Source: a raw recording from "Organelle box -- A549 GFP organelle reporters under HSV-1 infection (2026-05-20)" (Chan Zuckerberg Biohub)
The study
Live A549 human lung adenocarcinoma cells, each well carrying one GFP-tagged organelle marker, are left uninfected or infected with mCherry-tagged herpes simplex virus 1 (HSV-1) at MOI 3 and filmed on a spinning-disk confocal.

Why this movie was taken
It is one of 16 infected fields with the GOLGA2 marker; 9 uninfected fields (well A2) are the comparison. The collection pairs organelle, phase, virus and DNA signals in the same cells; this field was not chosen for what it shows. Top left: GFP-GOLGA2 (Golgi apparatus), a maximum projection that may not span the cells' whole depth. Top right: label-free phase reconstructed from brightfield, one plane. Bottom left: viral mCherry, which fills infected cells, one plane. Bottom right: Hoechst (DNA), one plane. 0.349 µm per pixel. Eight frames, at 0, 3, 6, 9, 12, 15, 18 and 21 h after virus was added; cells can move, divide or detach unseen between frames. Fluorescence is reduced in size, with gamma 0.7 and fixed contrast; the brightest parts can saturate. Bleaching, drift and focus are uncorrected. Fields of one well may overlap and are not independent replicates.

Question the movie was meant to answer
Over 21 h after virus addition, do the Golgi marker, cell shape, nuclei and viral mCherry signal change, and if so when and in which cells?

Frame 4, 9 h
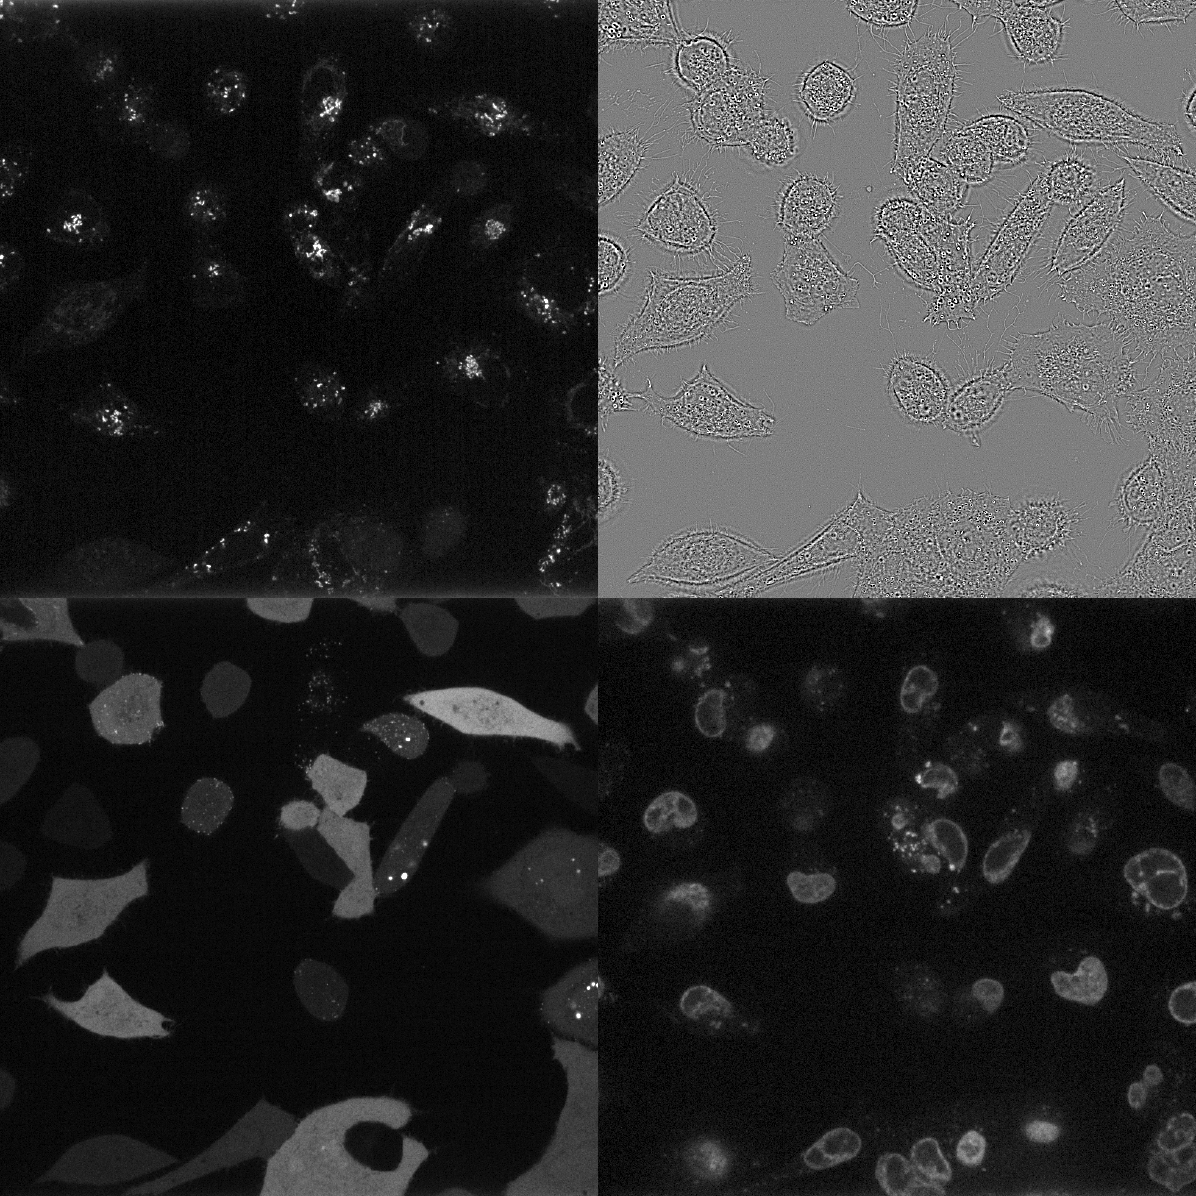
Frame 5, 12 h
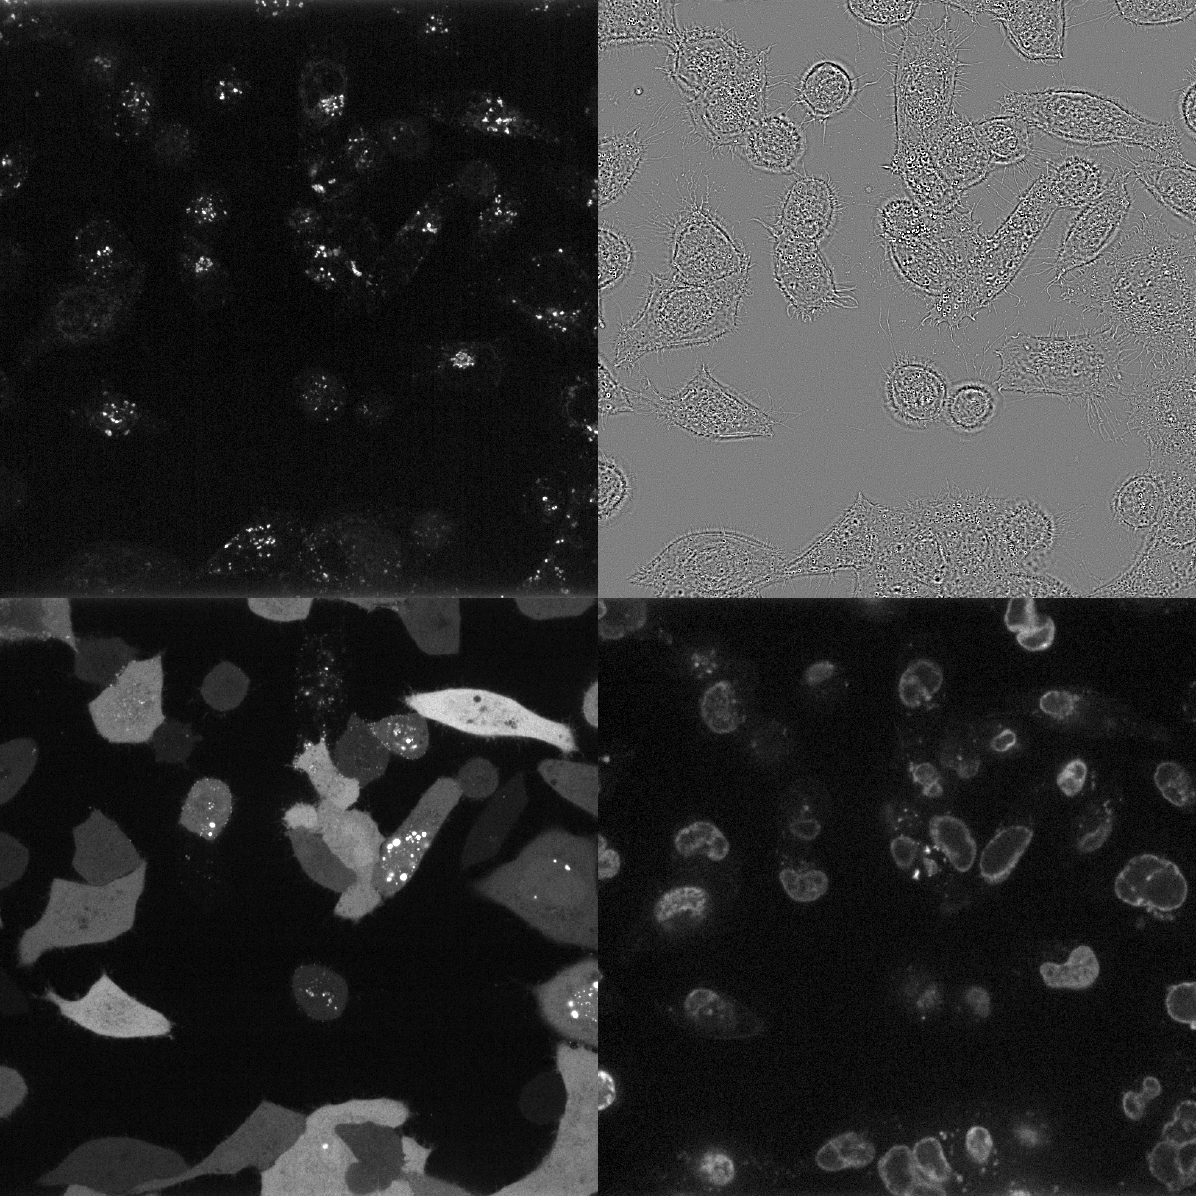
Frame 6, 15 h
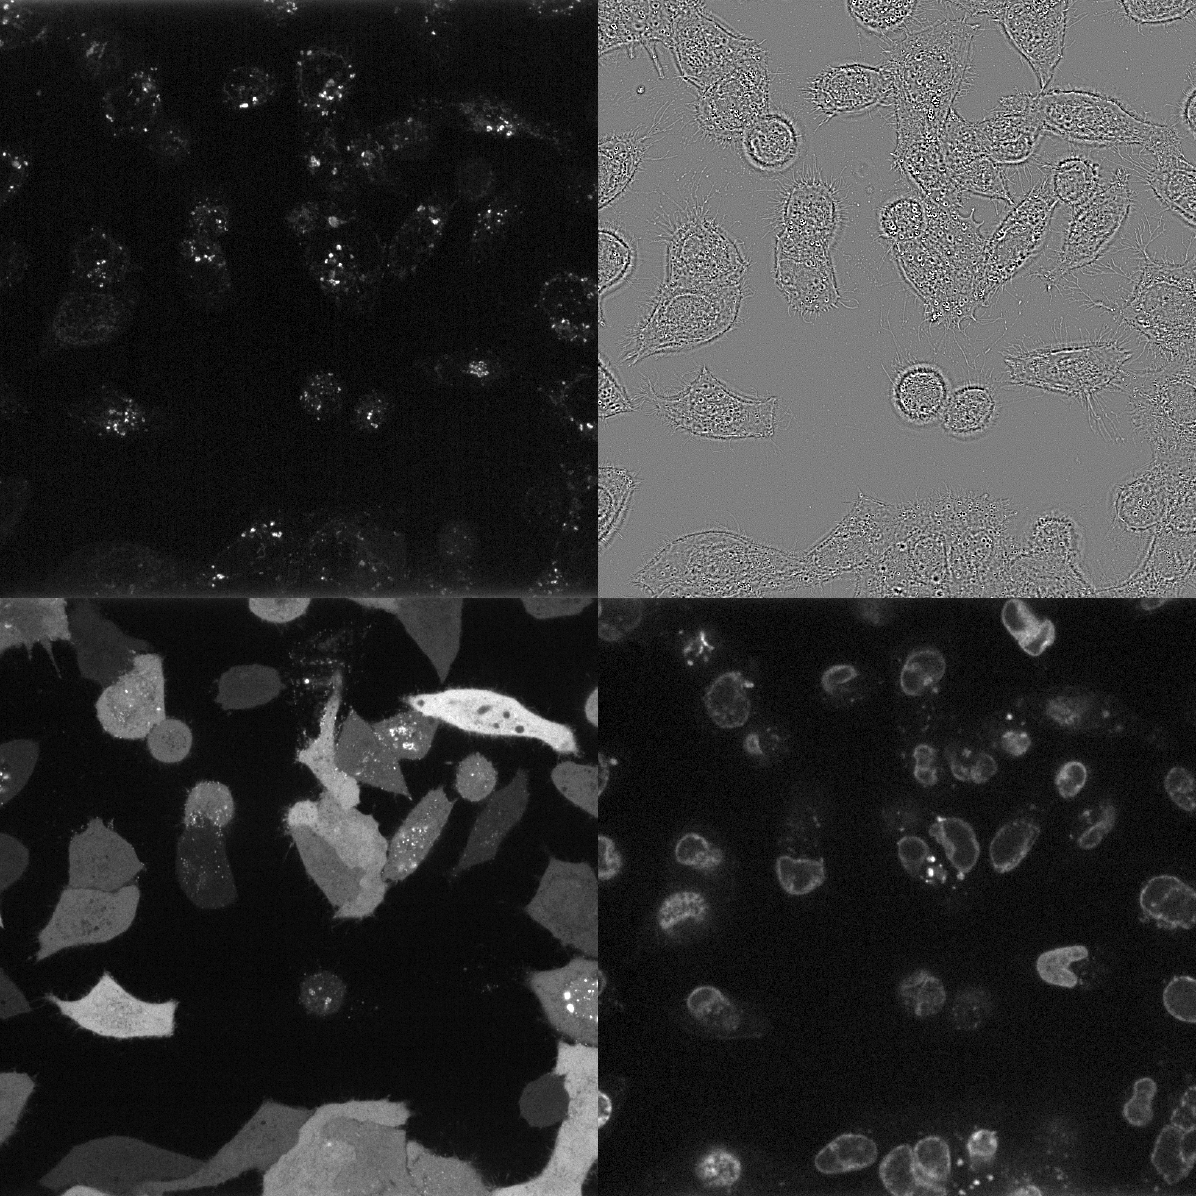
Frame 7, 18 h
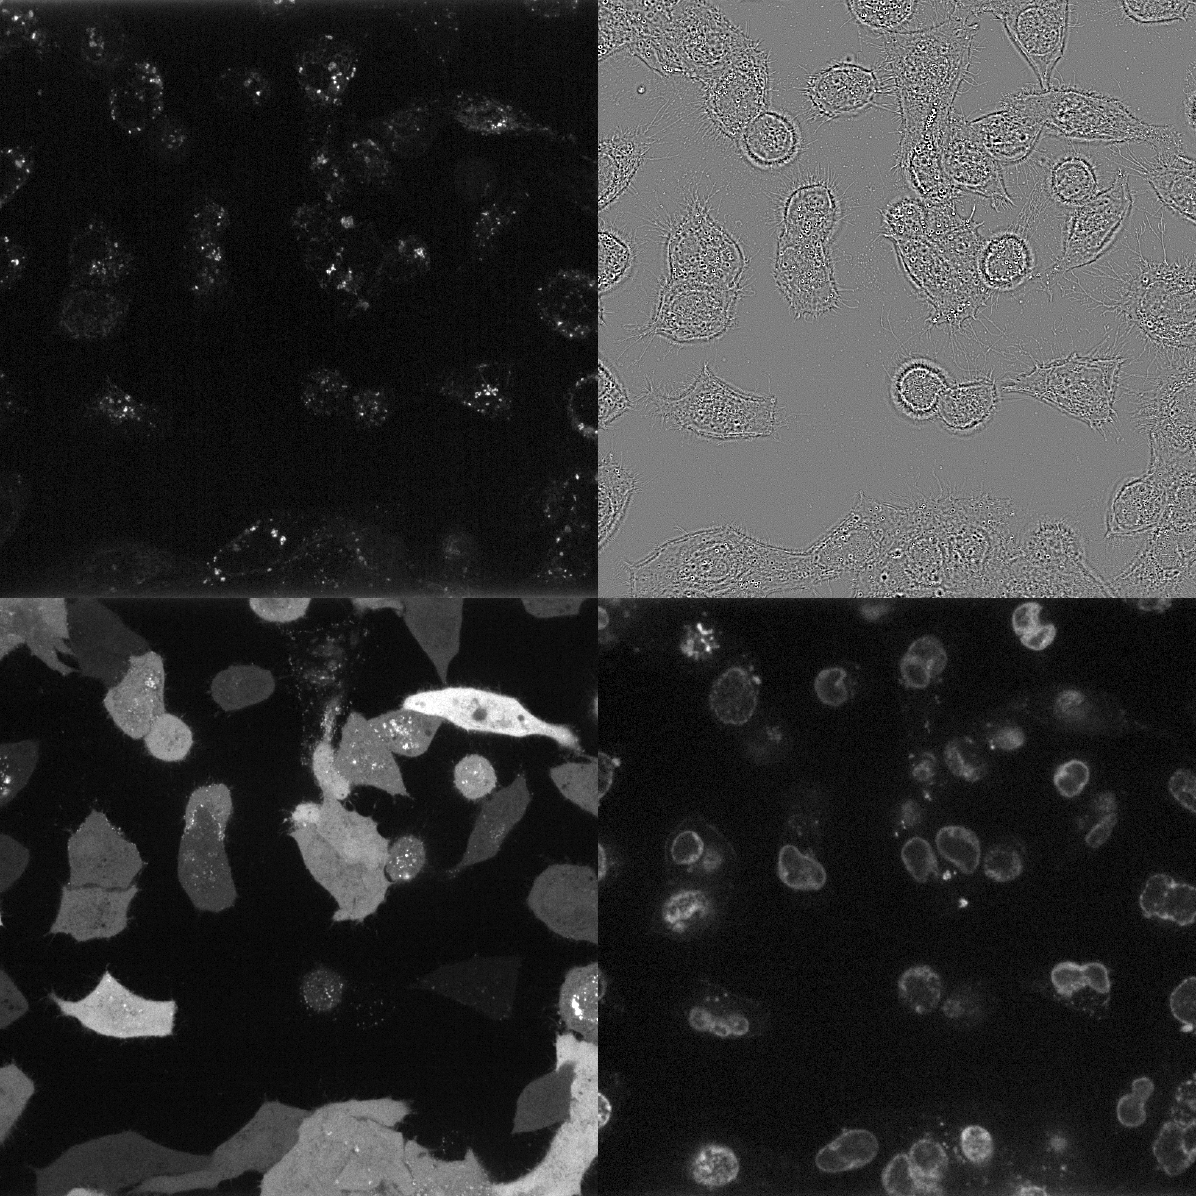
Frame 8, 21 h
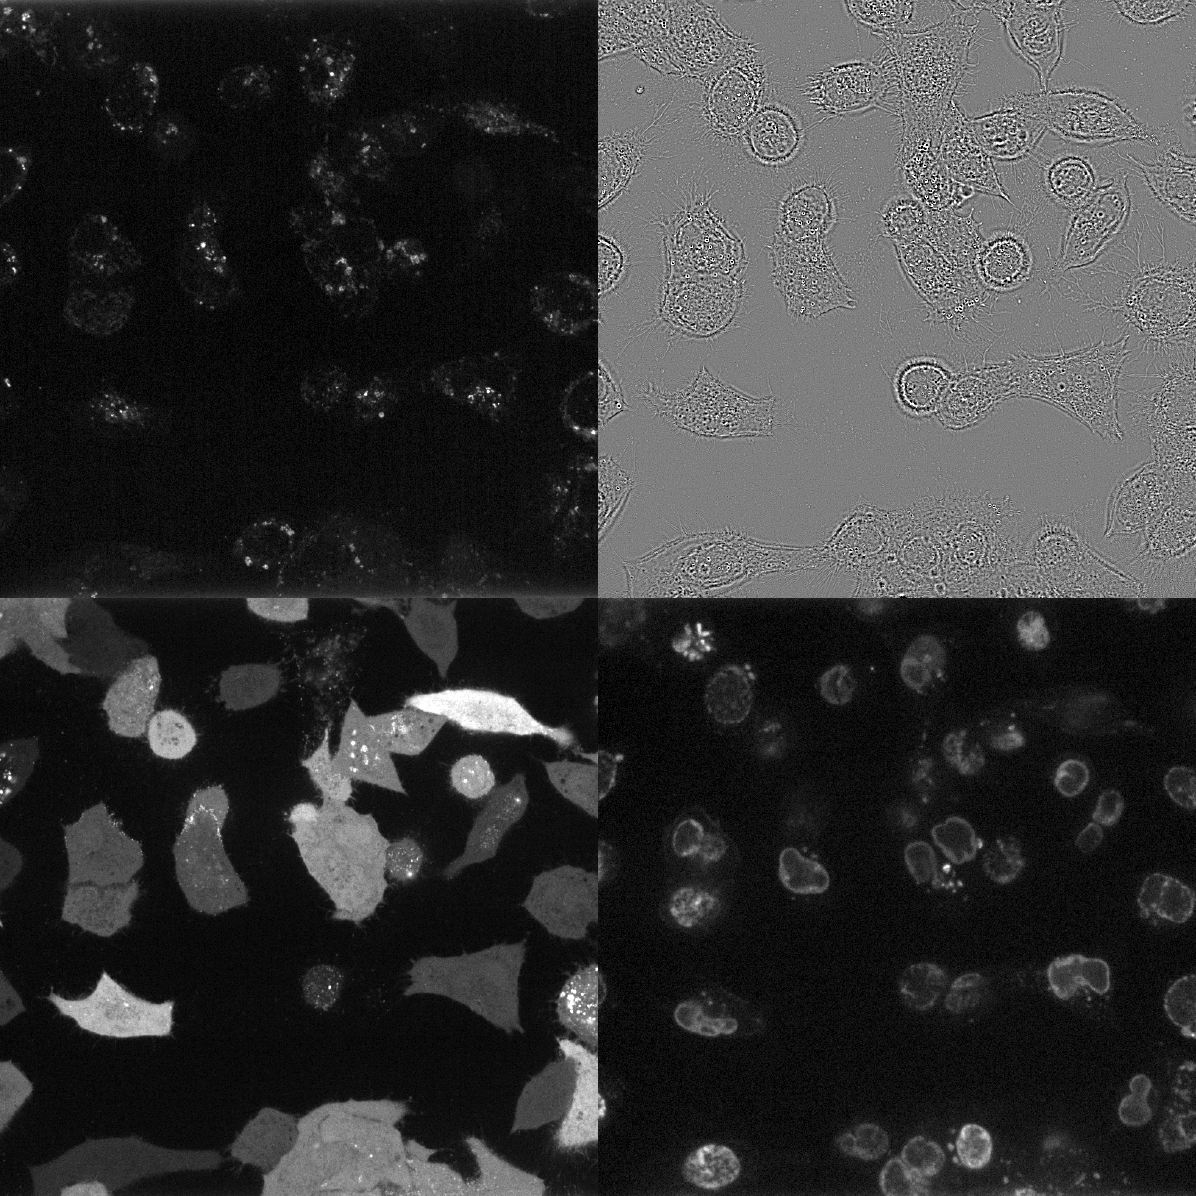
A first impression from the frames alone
Faint mCherry puncta may appear in late cells one interval before diffuse reporter. A few faint puncta seem to lie where the horseshoe cell sits at 15 h, before its diffuse mCherry at 18 h. Faint specks also seem to lie over the lower stacked cell at 12 h, before it fills at 15 h. The tall cell has puncta from 9 h and never fills evenly. The notes treat puncta mainly as something that multiplies in positive cells. Inference: late cells may first receive reporter-containing vesicles, debris or virus-associated material from neighbours and then express their own, which would favour secondary infection over a silent genome. The specks are near the detection limit and their assignment to cells is uncertain.

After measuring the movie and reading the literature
Red specks gather on cells not yet red
In a herpes-infected culture, cells not yet glowing red gather small red specks once other cells glow, but only one of three named cells clearly showed specks before its own glow, and specks did not predict which cells would light up.

First, what failed: the test that specks foretell filling came out negative. At 12-18 h, 3 of 8 specked cell-intervals (6 cells) were followed by filling, against 2 of 12 with fewer than two specks (P=0.35), and 9 of 10 cells that filled between 9 and 12 h had no specks at 9 h. The tests of cause (neutralising antibody, donor-recipient mixing, faster filming) cannot be run here.

What is seen. From 9 h, unfilled cells carry small mCherry specks. Uninfected fields give 0-2 spots per frame. Infected fields show a small excess at 0 h (3-10) that is gone by 3 h, well before the late rise. Specks are denser over unfilled cells than over bare substrate in 4 of 4 infected movies (3 independent areas), also at matched distance from filled cells. In B2_5 the difference is small and specks litter the substrate.

Only 1 of the 3 named cells shows the claimed order. The horseshoe cell holds six specks at 15 h (0.3 expected), four of them near threshold; it has no even signal and its nucleus is unchanged; by 18 h it is filled. The lower stacked cell already has weak even fill at 12 h when its nine specks appear, and its DNA was already moving to the rim. The tall cell has 22 specks at 9 h, never fills evenly, yet looks infected, so it cannot test order. A fourth cell carries 2-13 specks for 9 h and never fills. In B2_15 two cells are possible repeats but ambiguous.

Explanation, inferred. Most likely (about 60%) material released by filled cells collects on or in unfilled cells regardless of later expression. Next (about 22%) is the cell's own reporter gathered in vesicles, which suits the stacked and tall cells. Specks delivering the infection (about 12%) remains possible for the horseshoe cell. Donor, uptake, virus content and cause are untested, and neither secondary infection nor a silent genome is decided.

Limits. The mCherry is one plane, not a projection or average, so processing did not make the specks; but signal at other depths, gamma and 8-bit scaling could hide weak fill, and 3 h gaps hide order.

Print. There is no source paper. The nearest opened paper, PMC5923088, shows endocytosed HSV-1 microvesicles starting infection, using isolated vesicles and fixed cells. PMC6570482 reads late onset peaks as probable secondary infection. What is left as new is one live example of specks before fill: a weak new case of a known kind.

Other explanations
(a) Puncta carry the virus that infects the late cell: about 12%. For: horseshoe order; feasible timing, since first-wave reporter appears between 3 and 6 h. Against: 1 clear cell; 11 of 15 tracked fillers had no puncta one frame earlier; no predictive power. Secondary infection may occur without visible puncta and is not tested here.
(b) The cell's own reporter concentrated in vesicles or aggregates: about 22%. For: stacked cell has puncta and weak fill together with early nuclear change; tall cell and the B2_10 punctate cell show infected-looking nuclei with little diffuse signal. Against: horseshoe interior not above background at 15 h; substrate specks.
(c) Inoculum particles: about 3%. The small 0 h excess is gone by 3 h, and particles too dim to detect are not excluded, but late accumulation is unexplained.
(d) Noise, hot pixels, autofluorescence: under 2% for the group; any of the four faintest horseshoe spots could be noise.
(e) Neighbour's filopodia or footprints lying over the cell: plausible for the B2_15 cell at 12 h; unlikely for the horseshoe spots, 39-91 px from bright signal.

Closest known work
Nearest: PMC5923088 (opened, passages): microvesicles from HSV-1-infected oligodendrocytic cells contain virions, are endocytosed by naive cells and start productive infection. Same: infected-cell material reaching naive cells. Different: isolated vesicles, fixed cells, no live puncta-then-reporter order. Left as new: only a live single-cell example in A549 cells, n=1.
PMC5742154 (opened) and PMC4822280 (opened), reviews: light particles and vesicles deliver viral proteins to uninfected cells; passages read give no live order.
PMC6570482 (opened): live ICP4-YFP imaging with onset peaks at 8 and 11 h read as probable secondary infection; no puncta in passages read.
PMC4431828 (opened): cell-associated varicella-zoster and HSV-1 infection transfers fluorescent protein to axons by fusion, with puncta; neurons.
PMC5671993 (abstract only): onset of HSV-1 expression can vary by more than 3 h, so late filling alone does not require secondary infection. PMC4810564, PMC9241892 (abstracts only).

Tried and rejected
Noise and autofluorescence: rejected for the group by uninfected wells. Nearness to filled cells as the sole cause of the enrichment: rejected by distance matching in main, B2_10 and B2_15, and only weakly in B2_5. A stricter threshold (8) keeps the enrichment. Drift: 0-7 px between frames. Projection or averaging: mCherry is a single plane, so neither creates the puncta; but one plane can hide diffuse signal elsewhere in depth, and gamma, 8-bit scaling and video compression limit faint diffuse signal. Raw data were not available. Detector counts inside filled cells include texture and were not used. Correction: an earlier draft said there was no early excess; there is a small one at 0 h. First tracking run gave no output, rewritten; it links nearest nuclei within 22 px and may mislink. Not possible here: neutralising antibody, donor-recipient mixing, 10-15 min intervals, unscaled data.

